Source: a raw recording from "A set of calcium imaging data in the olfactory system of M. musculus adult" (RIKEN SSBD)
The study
In vivo two-photon calcium imaging of the adult mouse olfactory system, from sensory neurons to mitral/tufted (M/T) cells, compares activity during nasal airflow and during odors at several dilutions.

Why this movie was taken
It is one of repeated trials on field posterior4 at airflow rates of 50, 100, 200 and 300 (probably mL/min); this is rate 200, trial 4. It shows M/T cell dendrites in olfactory bulb glomeruli, expressing GCaMP (variant not recorded; brighter when calcium rises). Both panels show the same 509 x 509 µm field, 1.99 µm per pixel. Left: fluorescence in gray, fixed contrast, lightly smoothed. Right: dF/F against the mean of 0-9 s, blurred by 4 µm: black no change, red +30%, yellow +80%, white +150% or more, blue -25%, cyan -50%. 104 frames, 0.429 s apart, each a 3-frame running mean, cover 0.0-44.2 s of a 45 s recording. Airflow times are not recorded; onset near 13 s is only inferred from sampled trials of this series, and the end is unknown. Motion and bleaching are uncorrected and detector offset is not subtracted. Single sniffs cannot be resolved; fast flicker or banding may be aliasing.

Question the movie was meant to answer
Does the calcium signal in the glomeruli change during nasal airflow, and if so where, when and in which direction?

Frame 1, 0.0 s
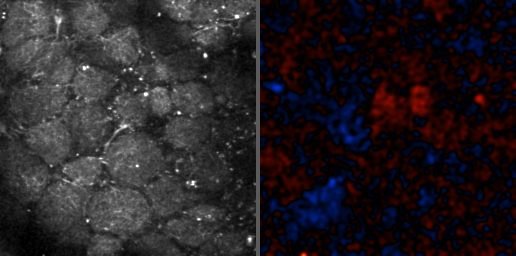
Each rounded territory here is a glomerulus, a ball of neuropil where the axons of sensory neurons that express the same odorant receptor synapse onto the apical dendritic tufts of mitral and tufted cells. GCaMP in those dendrites reports calcium entering through glutamate receptors and voltage-gated channels, so it follows excitation from the nose as well as the inhibition imposed by periglomerular and other local interneurons. The tufts fill territories roughly 45-115 µm across, separated by darker borders, and a few bright processes between them are probably primary dendrites entering their glomeruli.

In other work, many olfactory sensory neurons respond to mechanical pressure as well as odor, so airflow alone can drive glomeruli. It can also recruit inhibition, so the dendrites' calcium could rise or fall, and differently in each glomerulus.

For now the network is in its resting period, before the inferred onset, but it is not silent. Two neighboring central glomeruli sit modestly above their own baseline, while a large one and another nearer the center sit below theirs. Because these deviations follow glomerular outlines, they probably reflect ongoing, perhaps breathing-related, input shared by the dendrites of each glomerulus. The fine mottling elsewhere is mostly noise, and no glomerulus is strongly activated.

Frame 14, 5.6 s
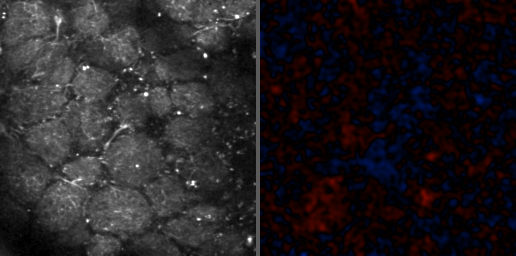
The M/T dendrites keep up slow, low-amplitude spontaneous activity, and neighboring glomeruli follow different time courses. The two raised central glomeruli lose most of their excess calcium within about 1 s, probably the tail of an earlier bout of input as calcium is cleared. The large lower-left glomerulus instead starts below its mean, recovers gradually over several seconds and ends modestly above it; the depressed glomerulus nearer the center also recovers, reaching slight, patchy elevation. Meanwhile, part of the large central glomerulus dips weakly.

Such opposing changes argue against a uniform illumination change or simple bleaching. They probably reflect glomerulus-specific shifts in sensory drive and local inhibition. Because the baseline includes this interval, "below" means lower than average, not necessarily inhibited. A process bordering the lower-left glomerulus climbs from the start and is above its baseline by 2-3 s, before the glomerulus itself is elevated; dendritic calcium or a slight focal shift could explain this. No strong, coordinated activation occurs, so these swings set the background against which an airflow response must be judged.

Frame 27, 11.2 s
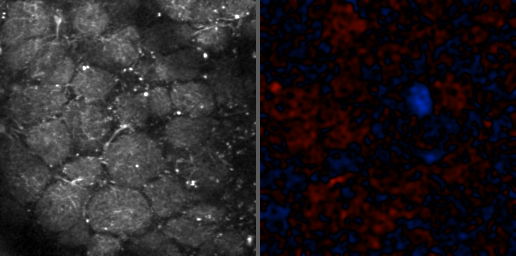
The M/T dendrites of one small glomerulus, right of center, lose calcium as a unit. Their signal dips near 6.4 s, nearly recovers, then falls again by 9.4 s and stays roughly 13% below baseline through 11.2 s. The loss fills the glomerulus and stops at its border, while the neighbor to its right is slightly raised at the end, so a global dimming is unlikely. These dendrites must have had calcium to lose; probably their tonic sensory drive weakened or periglomerular inhibition grew, and calcium was cleared. Because this precedes the inferred onset, it is most simply spontaneous, and repeats of this stimulus do not share it in step.

Elsewhere the changes are briefer. A left-central group rises around 7.3 s, then partly subsides, whereas a glomerulus to its left and the large central one dip near 8.6-9.4 s and largely recover by 11.2 s. The lower-left glomerulus slowly loses its elevation. The process along its border brightens again, which could be calcium or slight motion. No field-wide response appears.

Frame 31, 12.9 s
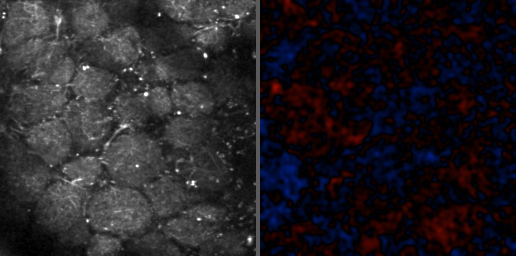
The M/T dendrites of the small glomerulus right of center regain their calcium. They stay low through 12.0 s, then recover over the next 0.9 s until only a faint, patchy deficit remains. This reversibility argues against bleaching and fits a transient loss of sensory drive or a bout of local inhibition that has now lifted. The right-hand neighbor loses most of its slight elevation as this happens, so the two again move in opposite directions; shared interneurons could link them, but one pairing cannot show that.

Meanwhile a glomerulus at the left edge sinks below baseline, most clearly from 12.4 s, and the large central one dips weakly. A lower-right glomerulus rises modestly. The glomerulus above the left-edge one stays slightly raised, while most of the left-central group settles back to about its baseline.

These changes are small, mixed in sign and within the range of the earlier spontaneous swings. They fall close to the inferred onset, and the running mean blurs timing, so an early airflow effect is possible but not demonstrated.

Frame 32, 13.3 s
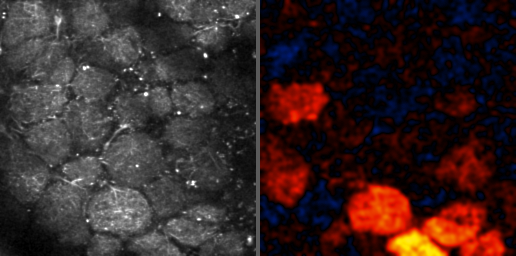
The M/T dendrites of a subset of glomeruli are suddenly and strongly excited, the first coordinated response in this trial. Within one 0.43 s step, one glomerulus at the lower margin reaches about +70%. Its large round neighbor and two lower-right glomeruli rise roughly 25-40%, two on the left 10-20%, and two on the right only weakly. The left-edge glomerulus reverses its earlier dip.

The timing matches the inferred airflow onset, so mechanosensitive sensory neurons are probably releasing glutamate together onto these tufts; a trace odor in the air could do the same. In other work, airflow drove sensory axons in about half of all glomeruli, with strength differing between them (PMC13116878). Calcium rises throughout each tuft and stops at its border, which fits input specific to each glomerulus rather than motion. Untouched neighbors, including the large central glomerulus, show how selective it is. Narrow, weak deficits beside active glomeruli could reflect lateral inhibition but barely exceed noise.

The running mean understates the rise's speed and can show it up to one frame early, so onset probably lies between 13.3 and 13.7 s. The modest lower-right rise at 12.9 s may be earlier spontaneous activity.

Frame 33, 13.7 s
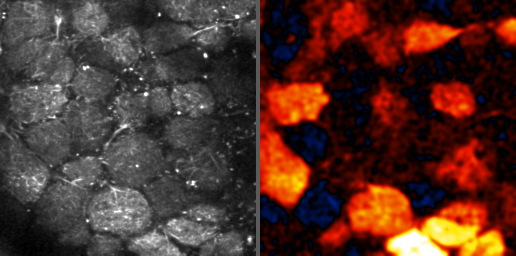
The airflow response is spreading and strengthening: M/T dendrites already excited gain more calcium while additional glomeruli join. The lower-margin glomerulus now reaches about +140%, close to the top of the displayed range; its two lower-right neighbors approach or exceed +80%, and the left pair climbs to about +45%. An upper-right glomerulus, near baseline one step earlier, jumps to roughly +40% and one at the right edge to +50%; a top-left one, a small central one and the territory around them rise more weakly. The later recruits probably receive weaker or slower sensory drive, or depend more on local excitatory circuits. The running mean spreads each rise over about three frames, so only the order, a lag of about one frame, is informative.

Two territories that were not excited, the lower-left glomerulus and the one above it, both beside the strongly active left-edge glomerulus, now fall slightly, only about 4% below baseline, throughout their outlines. That is still within the size of earlier spontaneous dips, so lateral inhibition is suggested rather than shown: active glomeruli may recruit periglomerular and short-axon cells that suppress tonic activity next door, though reduced sensory drive could look the same.

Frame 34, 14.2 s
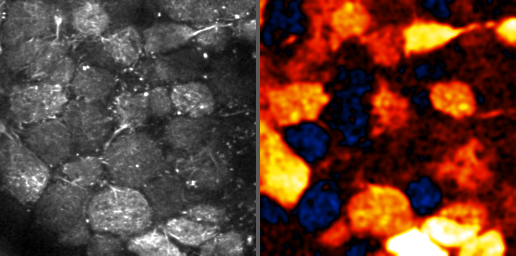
Excitation and suppression now grow together, sharpening the contrast between glomeruli. M/T dendrites of the later recruits gain fastest: the upper-right and right-edge glomeruli reach or pass +90%, and the top-left and small central ones strengthen, while the left-edge glomerulus also keeps climbing. The large round glomerulus near the lower margin barely gains. Because each frame averages three, such a flat top is what a burst already past its peak would give, so its drive has probably begun to fall.

A process leaving the upper-right glomerulus also brightens. If it is a primary dendrite, its calcium probably comes from action potentials spreading into it, suggesting that these cells are firing.

The two suppressed left-hand glomeruli darken more evenly, and a small one between the lower active glomeruli falls throughout its outline; all three are still only 7-10% below baseline. A weaker, patchy deficit appears in the left-central group. Loss alongside growing excitation supports lateral inhibition, which short-axon cells can carry between glomeruli (PMC7304284), although reduced sensory drive remains possible and being beside active glomeruli does not prove a connection.

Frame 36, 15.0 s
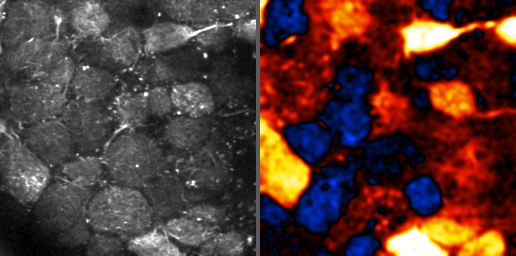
The airflow response is splitting into brief and sustained types. M/T dendrites of the large round glomerulus near the lower margin and of the upper glomerulus of the left pair, both early responders, fall from roughly +50% to a patchy +12% within 0.9 s. Allowing for the three-frame averaging, the round one's burst probably lasted well under a second and had peaked near 13.7 s. This loss probably reflects a steep drop in excitation, through receptor adaptation, synaptic depression or feedback inhibition of sensory terminals, with calcium then cleared. Two lower-right glomeruli also decline, whereas the left-edge glomerulus holds and the later-recruited upper-right pair climbs to about +150%, so the airflow itself has probably not ended.

Suppression deepens and widens: the left-central group is now low throughout, the lower-left deficit extends into the small glomerulus above it, and part of the large central glomerulus dips weakly. Its growth as some excitation fades suggests slower or longer-lasting inhibition, though withdrawn sensory drive could contribute.

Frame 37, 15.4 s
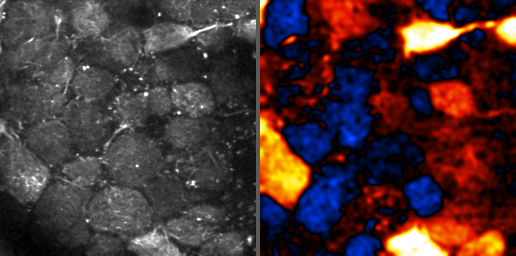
The airflow response is narrowing, but how long a glomerulus lasts does not simply follow how strongly it was driven. M/T dendrites of the top-left glomerulus fall from roughly +50% to +30%, the small central one drops by about half, and the round one on the right declines. One lower-right glomerulus, which had passed +120%, falls from +75% to +45%, and its neighbor from about +90% to +70%, whereas the left-edge one, which never exceeded about +85%, loses little. The lower-margin, upper-right and right-edge glomeruli stay near the top of the displayed range, so airflow has probably not stopped, although raw fluorescence shows the lower-margin one already losing about a quarter of its peak rise. Each receptor type's adaptation and each glomerulus's local inhibition probably set its own decay.

Suppression persists and reaches new territory: the small glomerulus beside the declining right-hand one now falls evenly below baseline, and a glomerulus above the left-central group turns patchily negative. The upper member of the left pair goes from a patchy remnant to mixed, near-zero patches, so its early excitation is spent. Outlasting inhibition fits this, but withdrawal of tonic sensory drive would look similar.

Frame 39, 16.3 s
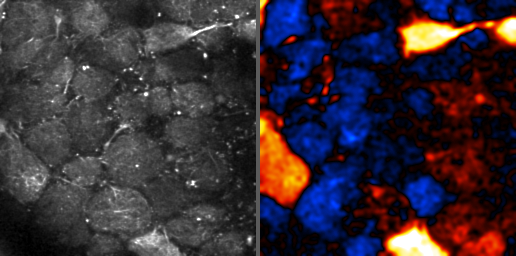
Suppression now takes over territory that was excited a second earlier. In the upper left, a glomerulus that had risen to about +20% at 14.6 s is 14% below baseline and its upper neighbor 17% below; the small glomerulus beside the upper-right one reverses in the same way. The upper glomerulus of the left pair also turns weakly negative, supporting an undershoot. The same M/T dendrites have gone from excitation to deficit, probably through inhibition outlasting their input or depressed sensory release. The glomerulus above the left-central group turns evenly negative by 15.9 s, while the older deficits barely deepen.

Excitation narrows to a few glomeruli. The round right-hand one falls from roughly +35% to a patchy +10%, the small central one returns to about baseline, and the top-left and two lower-right ones lose most of their excess. The lower-margin glomerulus slips only slightly, but the upper-right and left-edge ones drop more clearly, by a fifth to a quarter, so sustained excitation is also weakening. Unequal decay suggests adaptation at different rates rather than abrupt airflow offset.

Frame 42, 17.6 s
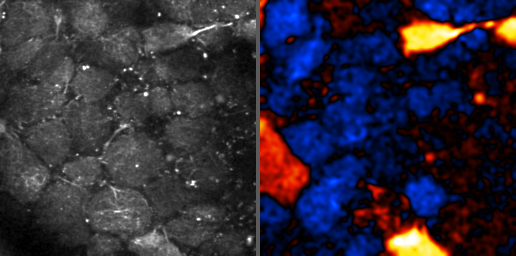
The airflow response keeps contracting, and another early responder now crosses into deficit. M/T dendrites of the round right-hand glomerulus lose their remaining patchy excess by about 17.2 s and lie weakly below baseline at 17.6 s, merging with the deficit of the small glomerulus beside them. This repeats the excitation-then-undershoot sequence of the left pair's upper member, probably because adapted or depressed sensory release no longer offsets lingering inhibition.

The left-edge glomerulus falls steadily from roughly +50% to +25%, and the lower-right ones fade toward baseline. The upper-right glomerulus slips by about 15%, and the lower-margin one leaves the top of the displayed range, its raw rise now about half of its early peak. Both are still strongly excited, so airflow has probably not stopped.

Two small round structures on the right, roughly the size of a cell body, keep their calcium as the surrounding neuropil fades, and the upper one gains some. They may be external tufted cell somata, where calcium rises late and clears more slowly than in fine dendrites. In the large round glomerulus, excess persists mainly along thick processes, though slight focal drift could contribute. Most older deficits hold, but the upper-left one deepens to about 24% below baseline.

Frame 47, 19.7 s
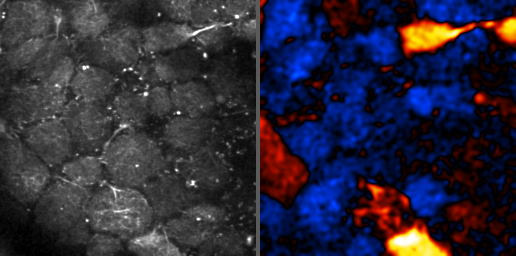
The airflow response is now mostly settling, but one early responder starts to regain calcium. M/T dendrites of the large round glomerulus near the lower margin dwindle almost to baseline by 18.0-18.4 s, then brighten steadily to about +12% on average by 19.7 s, with +25-30% along the thick branching processes and patchy gains between them. Renewed firing in a few cells, or partial recovery of sensory release, could explain it. A slight focal shift would also brighten thick branches, but a lower-right glomerulus recovers weakly too, and the same rise recurs at this time in repeats of the stimulus, so a real, stimulus-locked return of drive is more likely.

The left-edge glomerulus keeps decaying, from about +25% to +16%, and the upper-right one falls to about +70%, while the lower-margin one stays a little above +100%. Such divergence still argues against airflow having ended.

The lower of the two soma-sized structures fades by 18.9 s and the upper one weakens, consistent with slow calcium clearance. Suppression persists, and the small glomerulus beside the round right-hand one nearly doubles its deficit, to about 23%, so inhibition or lost tonic drive has not yet lifted.

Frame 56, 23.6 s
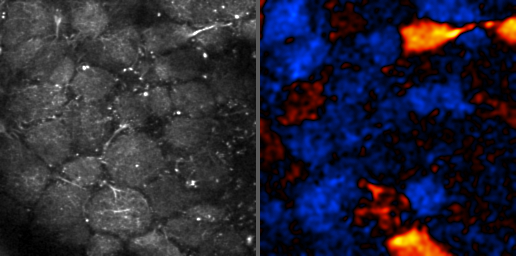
The airflow response weakens further, and each glomerulus follows its own course. M/T dendrites of the left-edge glomerulus decay steadily from about +16% to baseline by about 22.5 s. Meanwhile the glomerulus just above, apparently the left pair's upper member, climbs out of its undershoot to weak, patchy excess, starting along its lower border at 20.6-21.0 s and filling in by 22.3 s. Its inhibition may have lifted, or sensory release may have partly recovered; this opposing change again argues against a uniform artifact.

The large round, lower-margin and one lower-right glomerulus dip around 21.0-21.5 s and recover near 22.3 s, the lower-margin one going from +75% back to +90%. Repeats of this stimulus show the same dip and recovery at the same times, so the fluctuation is locked to the stimulus rather than to free breathing or drift; paced airflow aliased by the slow scan could also produce it. From about 23.2 s the lower-margin and right-edge glomeruli then drop, the former to roughly +55% by 23.6 s, perhaps the leading edge of a larger loss of drive.

Suppression persists, but the lower-left deficit begins to ease after about 21.5 s, and the one beside the round right-hand glomerulus becomes shallower.

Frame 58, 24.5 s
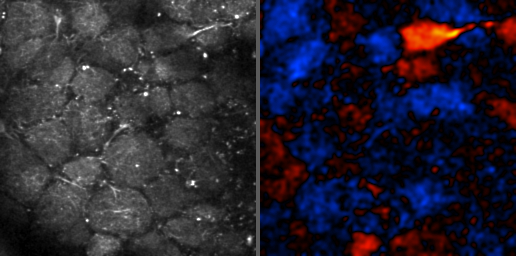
The airflow response now collapses in several glomeruli at once while some suppressed ones rebound, the first good sign that airflow has stopped, after about 10 s. M/T dendrites of the lower-margin glomerulus fall from roughly +55% to +7% within 0.9 s, far faster than their earlier slow decay. The right-edge glomerulus drops sharply too, and the large round one and the left pair's upper member lose their patchy excess. The upper-right one declines less, so its calcium clears more slowly or some drive persists.

Meanwhile a small bottom-edge glomerulus, below the large round one and suppressed during the response, jumps from about baseline to +23%, and one beneath the upper-right glomerulus rises to +17%. Part of the left-central group crosses from deficit to weak excess, the left-edge glomerulus gains slightly, and the lower-left deficit becomes shallower. Release from lateral inhibition, with tonic input returning, could explain this; so could a true off-response, as described in juxtaglomerular cells after odor (PMC3578271). Repeats and other flow rates rebound in these same two glomeruli at about this time. Deficits persist at upper left and on the right, so recovery is uneven.

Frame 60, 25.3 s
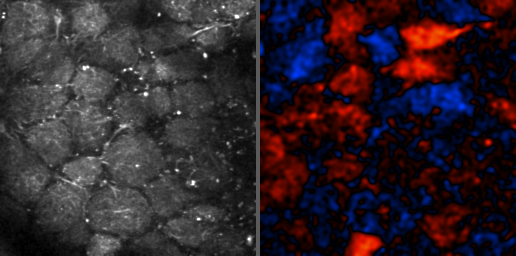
The M/T dendrites move further into rebound, which strengthens the case that airflow has ended. A round glomerulus above the left-central group goes from about baseline to roughly +17%, mostly by 24.9 s. Excess calcium spreads leftward through the left-central group, and the top-left glomerulus refills. The glomerulus below the upper-right one climbs to roughly +30%, and the small bottom-edge glomerulus to +34%. Most of these were suppressed during the response, so they now overshoot rather than simply recover, probably because inhibition has lifted and tonic input or intrinsic rebound excitability adds calcium. An airflow-off response in sensory neurons remains possible.

The upper-right glomerulus and its outgoing process keep losing calcium, the tuft from roughly +40% to +35%, consistent with slow clearance after drive ends. The lower-margin glomerulus, the strongest responder, is back to baseline and stays there while its bottom-edge neighbor brightens, so the two do not share one drive.

The small glomerulus beside the upper-right one and the right-hand pair barely change, so their suppression probably has a longer-lasting cause, such as depressed sensory release. The upper-left deficit eases in part. The persistence also argues against field-wide brightening.

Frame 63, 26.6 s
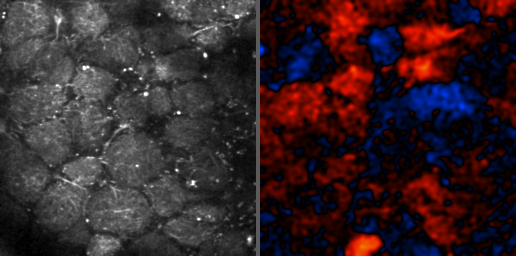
The M/T dendrites continue their post-response rebound, now filling whole glomeruli rather than patches. The upper member of the left pair, an early responder that had undershot, gains calcium across most of its outline, from about baseline to +13% by 26.2 s and +18% by 26.6 s. The round glomerulus above the left-central group and the top-left one strengthen too, and the small bottom-edge glomerulus climbs to about +44%. Because much of this territory was suppressed during the response, its overshoot still fits lifted inhibition with returning tonic drive, though an airflow-off response remains possible.

The upper-left deficit shrinks from its margins to a weaker core, so that suppression is reversible but slower to lift. The small glomerulus between the lower responders crosses from deficit to weak excess. The one beside the upper-right glomerulus and the right-hand pair stay low, perhaps because their sensory release remains depressed.

Rebound is not uniform: the left-edge glomerulus loses about half of its slight excess while a lower-right one rises modestly. The upper-right glomerulus keeps decaying slowly, and the lower-margin one stays at or just below baseline, so its drive has not returned.

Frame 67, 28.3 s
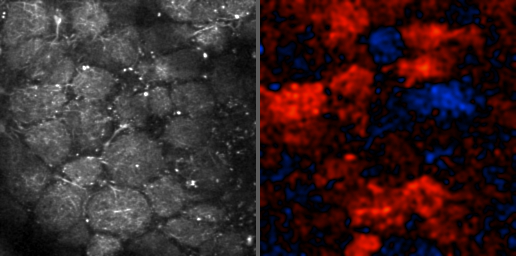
The M/T dendrites are leaving suppression at different rates, and one early responder is excited again. The large round glomerulus near the lower margin stays weakly raised, mainly along its thick branches, until 27.9 s. By 28.3 s excess calcium fills much of the finer neuropil too, averaging about +15%. That spread favors renewed input or firing over focal shift alone. The small bottom-edge glomerulus just below it instead falls from roughly +44% to +25%, so its rebound is a transient lasting a few seconds and the two do not simply share one drive.

The left pair's upper member climbs to about +25%, mostly by 27.5 s, while the round glomerulus above the left-central group fades slightly, so rebound peaks at different times. The upper-left deficit is essentially gone by 27.9 s, and the large central glomerulus moves to slightly positive, as expected if inhibition lifts or tonic drive returns. The small glomerulus beside the upper-right one and the right-hand pair's core stay low, so their suppression outlasts the rest.

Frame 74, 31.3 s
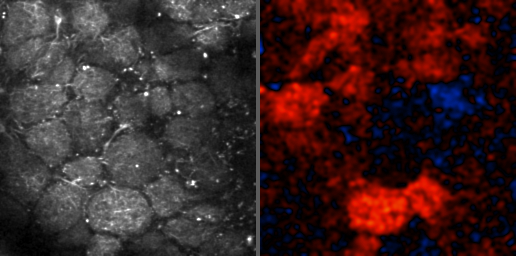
The M/T dendrites of the large round glomerulus near the lower margin undergo a slow second excitation. Calcium rises from about +15% to +26% by 29.6-30.0 s, fills the tuft almost to its border, and is still near +29% at 31.3 s. This whole-tuft rise strengthens the case for renewed input over focal shift along thick branches. It begins several seconds after the inferred offset and builds over seconds, so it is not direct airflow. The same slow rise recurs at this time in repeats at this flow rate but not at lower rates, so it is probably a flow-dependent aftereffect, such as recovery of sensory release or lifted inhibition, rather than a chance return of breathing-related drive. The right-hand neighbor strengthens too, more at its periphery than its core, while the small bottom-edge glomerulus keeps fading.

The small glomerulus beside the upper-right one finally loses its deficit, mostly between 28.8 and 30.9 s, and the right-hand pair's deficit contracts. Even the longest suppression is therefore reversible. The upper-right glomerulus and the one below it fall toward +15%.

An oblique band crossing the former upper-left deficit brightens after 30.0 s; since it follows fibers, dendritic calcium or slight focal drift could explain it.

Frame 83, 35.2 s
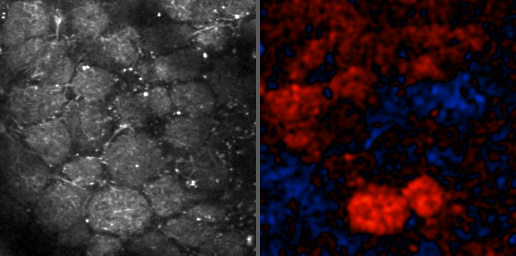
The network is partly returning to glomerulus-specific spontaneous activity, with new deficits appearing several seconds after the inferred offset. M/T dendrites at the left margin, just above the large lower-left glomerulus, drop weakly below baseline mainly between 31.8 and 32.6 s. The deficit then extends into the lower-left glomerulus and persists, at only about 5%. This onset is too quick for bleaching alone; weakened tonic input or renewed local inhibition probably explains it. It starts away from the excited large round glomerulus, so simple inhibition spreading outward from there is unlikely.

The large round glomerulus peaks near +30% around 31.7-32.6 s and eases to about +23%, while its right-hand neighbor's core fills by 35.2 s. These two tufts thus retain selective drive. The small bottom-edge glomerulus returns to about baseline.

In the right-hand pair, the small glomerulus briefly rises to about +9% near 32.6 s, then drops back below baseline, so the deficit re-expands toward the center and its earlier contraction was not a lasting recovery. A thick process beside the large central glomerulus also dims from about 33.9 s, through calcium loss or slight focal drift. The left and upper-left rebounds subside modestly.

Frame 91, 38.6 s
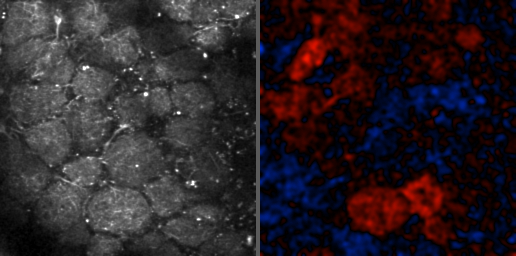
The second excitation is now fading. M/T dendrites of the large round glomerulus fall from about +23% to +12%, mostly after 36.9 s, and its right-hand neighbor's core dims by 38.6 s while its periphery stays raised. Their close timing suggests a shared drive waning, although earlier they diverged. The small bottom-edge glomerulus, which had rebounded when airflow apparently ended, slips about 8% below baseline by 38.2 s, while the lower-margin responder stays at baseline. This late deficit probably reflects reduced tonic release or renewed inhibition, with some bleaching possible.

The left-hand rebound keeps subsiding, and the right-hand deficit becomes more continuous toward the center, so inhibition or lost drive persists there. Against this decline, the oblique upper-left territory rises from about +12% to +21% after 37.3 s, as a deficit forms along its left flank. Local activity with lateral inhibition could do this, but thin processes elsewhere brighten or dim at about the same time, so slight tissue movement or focal drift may contribute.

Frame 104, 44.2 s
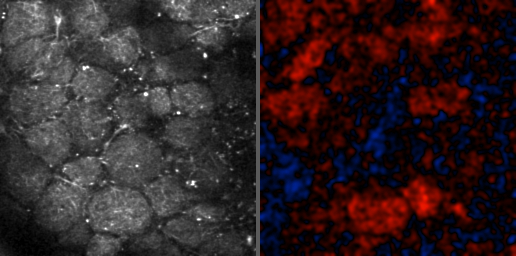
The M/T dendrites end the trial in glomerulus-specific fluctuations, with even the longest-suppressed territory now above baseline. In the right-hand pair, the small glomerulus crosses from deficit to weak excess by 40.3 s. The round one follows over the next few seconds, and both sit near +10% at 44.2 s. Lifted inhibition or recovered sensory release could explain this; the staggered timing argues against one shared switch.

The lower-left glomerulus and the small bottom-edge one also lose their deficits, so bleaching cannot explain those dips. Deficits persist at the left margin and beside the large central glomerulus, partly along its thick process, where focal drift remains possible.

The large round glomerulus regains calcium to about +19% around 40.3-41.2 s before easing again, so its second excitation waxes and wanes rather than simply fading. Its right-hand neighbor's core fills in.

Overall, this trial supports selective excitation from 13.3-13.7 s, with simultaneous suppression elsewhere and uneven recovery. The late excesses in the large round glomerulus, left pair's upper member and upper left recur in repeats and are probably slow aftereffects of the stimulus; the weak late deficit at the left margin does not recur and is probably spontaneous, though slow drift may contribute.

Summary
Mitral/tufted (M/T) dendrites receive glutamate from sensory axons in their glomerulus, while local interneurons inhibit them. GCaMP reports the calcium this balance leaves. From 0 to 12.9 s, individual glomeruli drifted modestly up or down. At 13.3-13.7 s one subset was excited together, and a second followed about one frame later. The lower-margin glomerulus exceeded the +150% display limit by about 14 s. Suppression began weakly, about 4% at 13.7 s, and deepened to roughly 15-25% by 17.6 s. Meanwhile most responders decayed, some into deficit; the lower-margin, upper-right and right-edge tufts stayed strong, although the lower-margin one had lost about half its peak rise by 17.6 s. Excitation collapsed from 23.2 to 24.5 s, probably at airflow offset after about 10 s, and other glomeruli rebounded, notably a small bottom-edge one. Recovery was uneven, and slow excesses and deficits remained to 44.2 s.

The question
Largely answered. Calcium does change, selectively and in both directions. Excitation appears at 13.3-13.7 s in lower-margin, lower-right, left and upper-right glomeruli. Suppression is faint beside active glomeruli at 13.7 s and much wider and deeper at 17.6 s. The strongest responses last until roughly 23.6-24.5 s; the 26.6 s frame shows rebound and remaining deficits. The onset clearly exceeds earlier spontaneous swings, and two repeats at this rate follow almost the same map and time course during the response, while activity before onset hardly matches. The pattern is therefore locked to the stimulus. However, airflow times are only inferred, and without an air-free control, airflow cannot be separated from trace odor or altered breathing. Sideways motion is under 0.5 µm; focal drift and bleaching weaken only the late, small changes. Residual detector offset makes percentages approximate.

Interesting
1. Excitation is brief in the large round glomerulus and the left pair's upper member, which then undershoots, as do the round right-hand and upper-left glomeruli. At rates 50 and 100 the first two stay excited for seconds; at 300 they fall below baseline (one trial each). Stronger flow may recruit more inhibition or depress sensory release; in other work, stronger odor drive deepened suppression in some M/T glomeruli (PMC11908152). The sequence is clear; its cause is uncertain. Image sensory-terminal calcium and glutamate while blocking GABA receptors; monitor blood volume, which can mimic dimming.

2. The small bottom-edge glomerulus and one below the upper-right responder rise only near the inferred offset. They do so at about the same time in every trial compared, even at low rates where the lower-margin response had ended seconds earlier. So they follow stimulus end, not that neighbor's silence. I am confident of the timing, less of whether it is an off-response or rebound from inhibition. Vary airflow duration with recorded valve times.

3. The large round glomerulus is excited again several seconds after offset, peaking near +30% at 32 s, also in both repeats but not at rates 50 or 100. Its right-hand neighbor, suppressed during airflow, rises with it. This is probably a flow-dependent aftereffect, with moderate confidence; repeat trials with sniffing recorded, then stimulate one glomerulus optogenetically.

